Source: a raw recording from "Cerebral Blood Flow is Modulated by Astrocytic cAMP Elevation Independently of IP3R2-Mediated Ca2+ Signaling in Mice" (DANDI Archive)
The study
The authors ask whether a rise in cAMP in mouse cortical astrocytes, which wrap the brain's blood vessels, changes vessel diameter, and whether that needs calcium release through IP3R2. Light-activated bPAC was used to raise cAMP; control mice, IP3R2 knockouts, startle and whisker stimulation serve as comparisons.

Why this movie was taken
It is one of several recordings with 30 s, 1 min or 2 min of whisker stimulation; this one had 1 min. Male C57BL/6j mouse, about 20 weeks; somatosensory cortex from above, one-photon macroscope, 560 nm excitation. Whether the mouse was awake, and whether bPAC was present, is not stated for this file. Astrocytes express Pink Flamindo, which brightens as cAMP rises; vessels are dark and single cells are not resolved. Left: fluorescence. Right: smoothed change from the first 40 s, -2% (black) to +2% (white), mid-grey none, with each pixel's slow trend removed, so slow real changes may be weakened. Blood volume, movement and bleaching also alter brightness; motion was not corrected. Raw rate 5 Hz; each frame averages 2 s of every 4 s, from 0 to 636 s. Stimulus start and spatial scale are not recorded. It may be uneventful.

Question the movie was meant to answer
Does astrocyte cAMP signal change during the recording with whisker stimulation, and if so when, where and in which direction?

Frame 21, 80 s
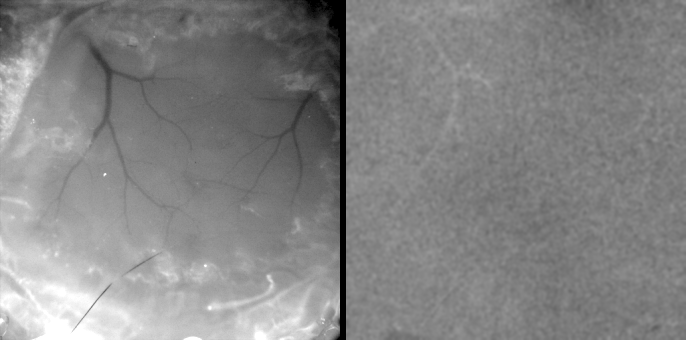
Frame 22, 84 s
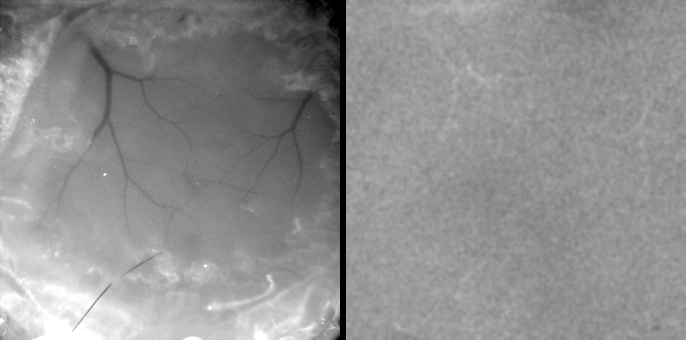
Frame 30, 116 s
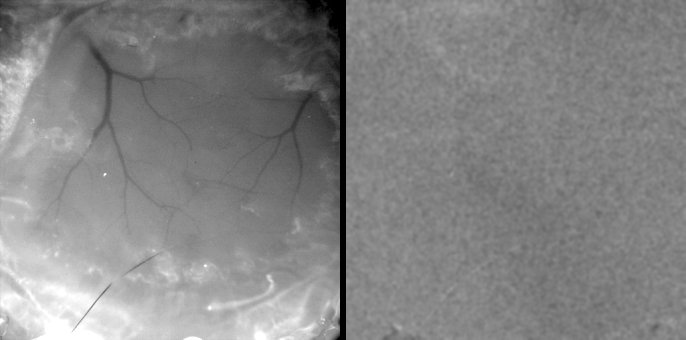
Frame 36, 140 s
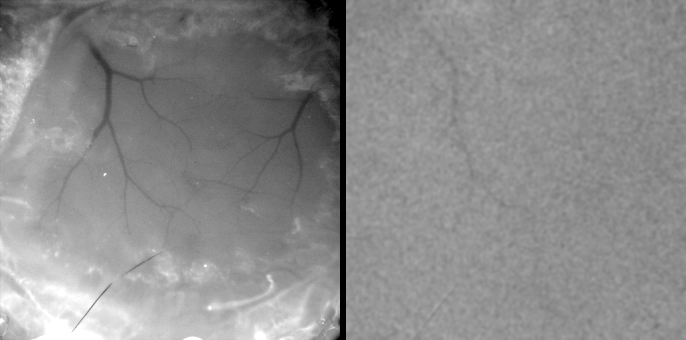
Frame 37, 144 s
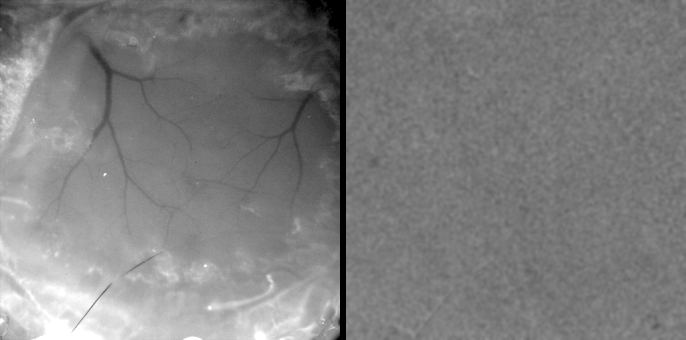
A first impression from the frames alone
The vessel tree brightens at the start of the response, then darkens after it ends. Seen: the tree brightens by about 0.2% at 68-80 s, fades by about 112 s, is dark along the trunk and central branch from 128 s (deepest at 136-140 s, about -0.15%) and recovers by 156 s. In the two-minute recording the dark phase comes a minute later, so it is probably linked to stimulus offset. Inference: if the tree is venous, its blood is better oxygenated first and less oxygenated afterwards, as when flow falls before oxygen use does; narrowing then widening is the alternative. Because the study asks about vessel diameter, it matters which one this is.

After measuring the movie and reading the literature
Brain surface vessels brighten, then darken after stimulation
In six recordings from four mice, the dark vessels on the brain's surface looked brighter early in whisker stimulation and darker for about half a minute around and after its end, probably because the blood in veins first carried more oxygen and then less, although oxygen was not measured.

What could not be tested comes first: oxygen, flow direction and stimulus times were not recorded, and no indicator-free or unstimulated movie was available. Cause is therefore inference.

Seen. In 6 of 6 movies (4 mice) the dark surface vessels brighten from about 64-84 s and darken around and after the inferred stimulus end. In the main movie the trunk is +0.20%, then -0.12%; the central branch is +0.06%, then -0.14%; side branches end near -0.03%. Across movies, brightening exceeded every later window in 20 of 21 paths and darkening in 19 of 21. The dark phase moves with duration: minimum 108 s for 30 s, 140 s for 1 min, 196 s for 2 min. These paths were hand-placed, mostly after seeing the maps, and are not independent.

Could processing have made it? Detrending did not create the fall: with none, vessels were darker after offset than before it in 21 of 21 paths. It does affect the zero line: only 17 of 21 then lie clearly below baseline. Averaging 2 s of every 4 s limits timing but cannot tie it to duration. The whole recording is shown. Movement reached 0.046 px at worst, 0.017 px in the main movie; it explains a one-sided trunk change, not the symmetric one.

Correction. The central branch darkens from about 88 s, before the trunk, so the dark phase is not purely an offset event.

Oxygen or calibre? Only the main trunk is wide enough to tell. In 4 of 4 measurements (one mouse) width changed far less than calibre change predicts, and at onset in one case the wrong way. So the trunk signal is mostly a change in contents. In thin branches the test cannot decide, and in the second mouse the middle vessel widened by 0.8-1.1% as it darkened, which speaks for some dilation there.

Drainage-path selectivity is strong in one mouse (2 of 2 movies), graded in a second (2 of 2), absent in a third (1 of 1) and untested in a fourth. I do not claim it generally.

Reading. Venous blood that is first more, then less oxygenated fits best (0.65), as deoxyhaemoglobin absorbs more at 560 nm; calibre alone is 0.2. Vein identity rests on shape and pattern.

Nearest work opened: deoxyhaemoglobin falls in draining veins during whisker stimulation (PMC12180670); a large-vessel undershoot is discussed in fMRI (PMC2500218); blood alters fluorescence (PMC12119086). The source paper was not found; the record does not mention this.

New is only that a duration-dependent vascular sequence is readable in these red cAMP movies. It is mainly a caution: haemoglobin changes may also affect their tissue signal, which I did not test.

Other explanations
1. Calibre change alone (narrowing then widening), artery or vein: 0.2. For: the middle vessel of the second mouse widens when dark; small branches cannot exclude it. Against: trunk width in 4 of 4 measurements, one mouse; in 16130441 the right vessel's fitted width goes the wrong way for dilation (+1.1% bright, -1.4% dark).
2. Slow venous dilation as an added part, mainly distally during stimulation: 0.4 as contributor (not exclusive). For: dark distal branch in mid-stimulus, width +0.9 and +0.7% (sd 0.2, 0.3). Against: width then falls or flattens (-0.9, +0.2%) when darkest.
3. Haematocrit or other blood content: 0.08. Not separable from oxygenation here.
4. Perivascular astrocyte cAMP: 0.04. Against: trunk change follows the lumen profile (depth alone R2 0.92 bright, 0.58 dark; 0.86 and 0.86 in the 2 min trial).
5. Movement: 0.02. It does cause the trunk's one-sidedness, but a shift term does not replace the symmetric dip change.
6. Detrending, averaging or display: 0.01; see full report.

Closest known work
Nearest opened: PMC12180670 (passages). Whisker stimulation in mice; deoxyhaemoglobin falls in draining veins; return to baseline becomes oscillatory after LNAME. Same: venous oxygenation rise. Differs: 2 s stimuli in the passages, multi-wavelength reflectance, no venous undershoot seen in passages read. 
PMC2500218 (passages): human fMRI; post-stimulus undershoot with a large-vessel component, cause debated. Same: fall after offset. Differs: species, method.
PMC11931294 (passages): awake mice, HbO/HbR/HbT in whisker artery, whisker vein and draining vein; locomotion, early HbT fall.
PMC12119086 (passages): blood volume and oxygenation alter GFP fluorescence in vivo. 
PMC11177117 (passages): widefield imaging with 560 nm red-indicator excitation and haemoglobin correction of green signals.
PMC6981284 (passages): Pink Flamindo in mouse cortex; no vessel signal seen in passages.
PMC10855442 (passages): photoacoustic vessel intensity and diameter in rats; no undershoot seen in passages.
Left as new: only the appearance of this sequence, with duration-dependent timing, in vessel contrast of red cAMP recordings.

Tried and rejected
Laminar venous streaming: trunk right half minus left half -0.16% (null sd 0.025), but left and central branches show the same sidedness and tissue moves by up to 0.017 px; rejected as movement.
Automatic vessel mask: unusable in 16130444 and 16130445; hand-placed paths used instead.
Template fit in 16130440: unusable (sd up to 1.2, off-window wrong sign); only core-minus-flank traces used.
16130440 off window starting 4 s after offset was weak (-0.04, sd 0.036, path a); clear at 8-24 s (-0.111, later minimum -0.082).
First version of this report said the left panel was un-detrended: checks had used my own quadratic. Repeated without detrending in a check. It also gave 0.2 to 0.9 as the dilation ratio for all vessels; a check replaces this by size-matched values.
Phase-correlation motion may be pulled to zero by sensor-fixed bright pixels; a check estimate preferred.
Stimulus times (about 64 s; offsets 94, 124, 184 s) are inferred from the response. Propagation speed not resolvable at 4 s.

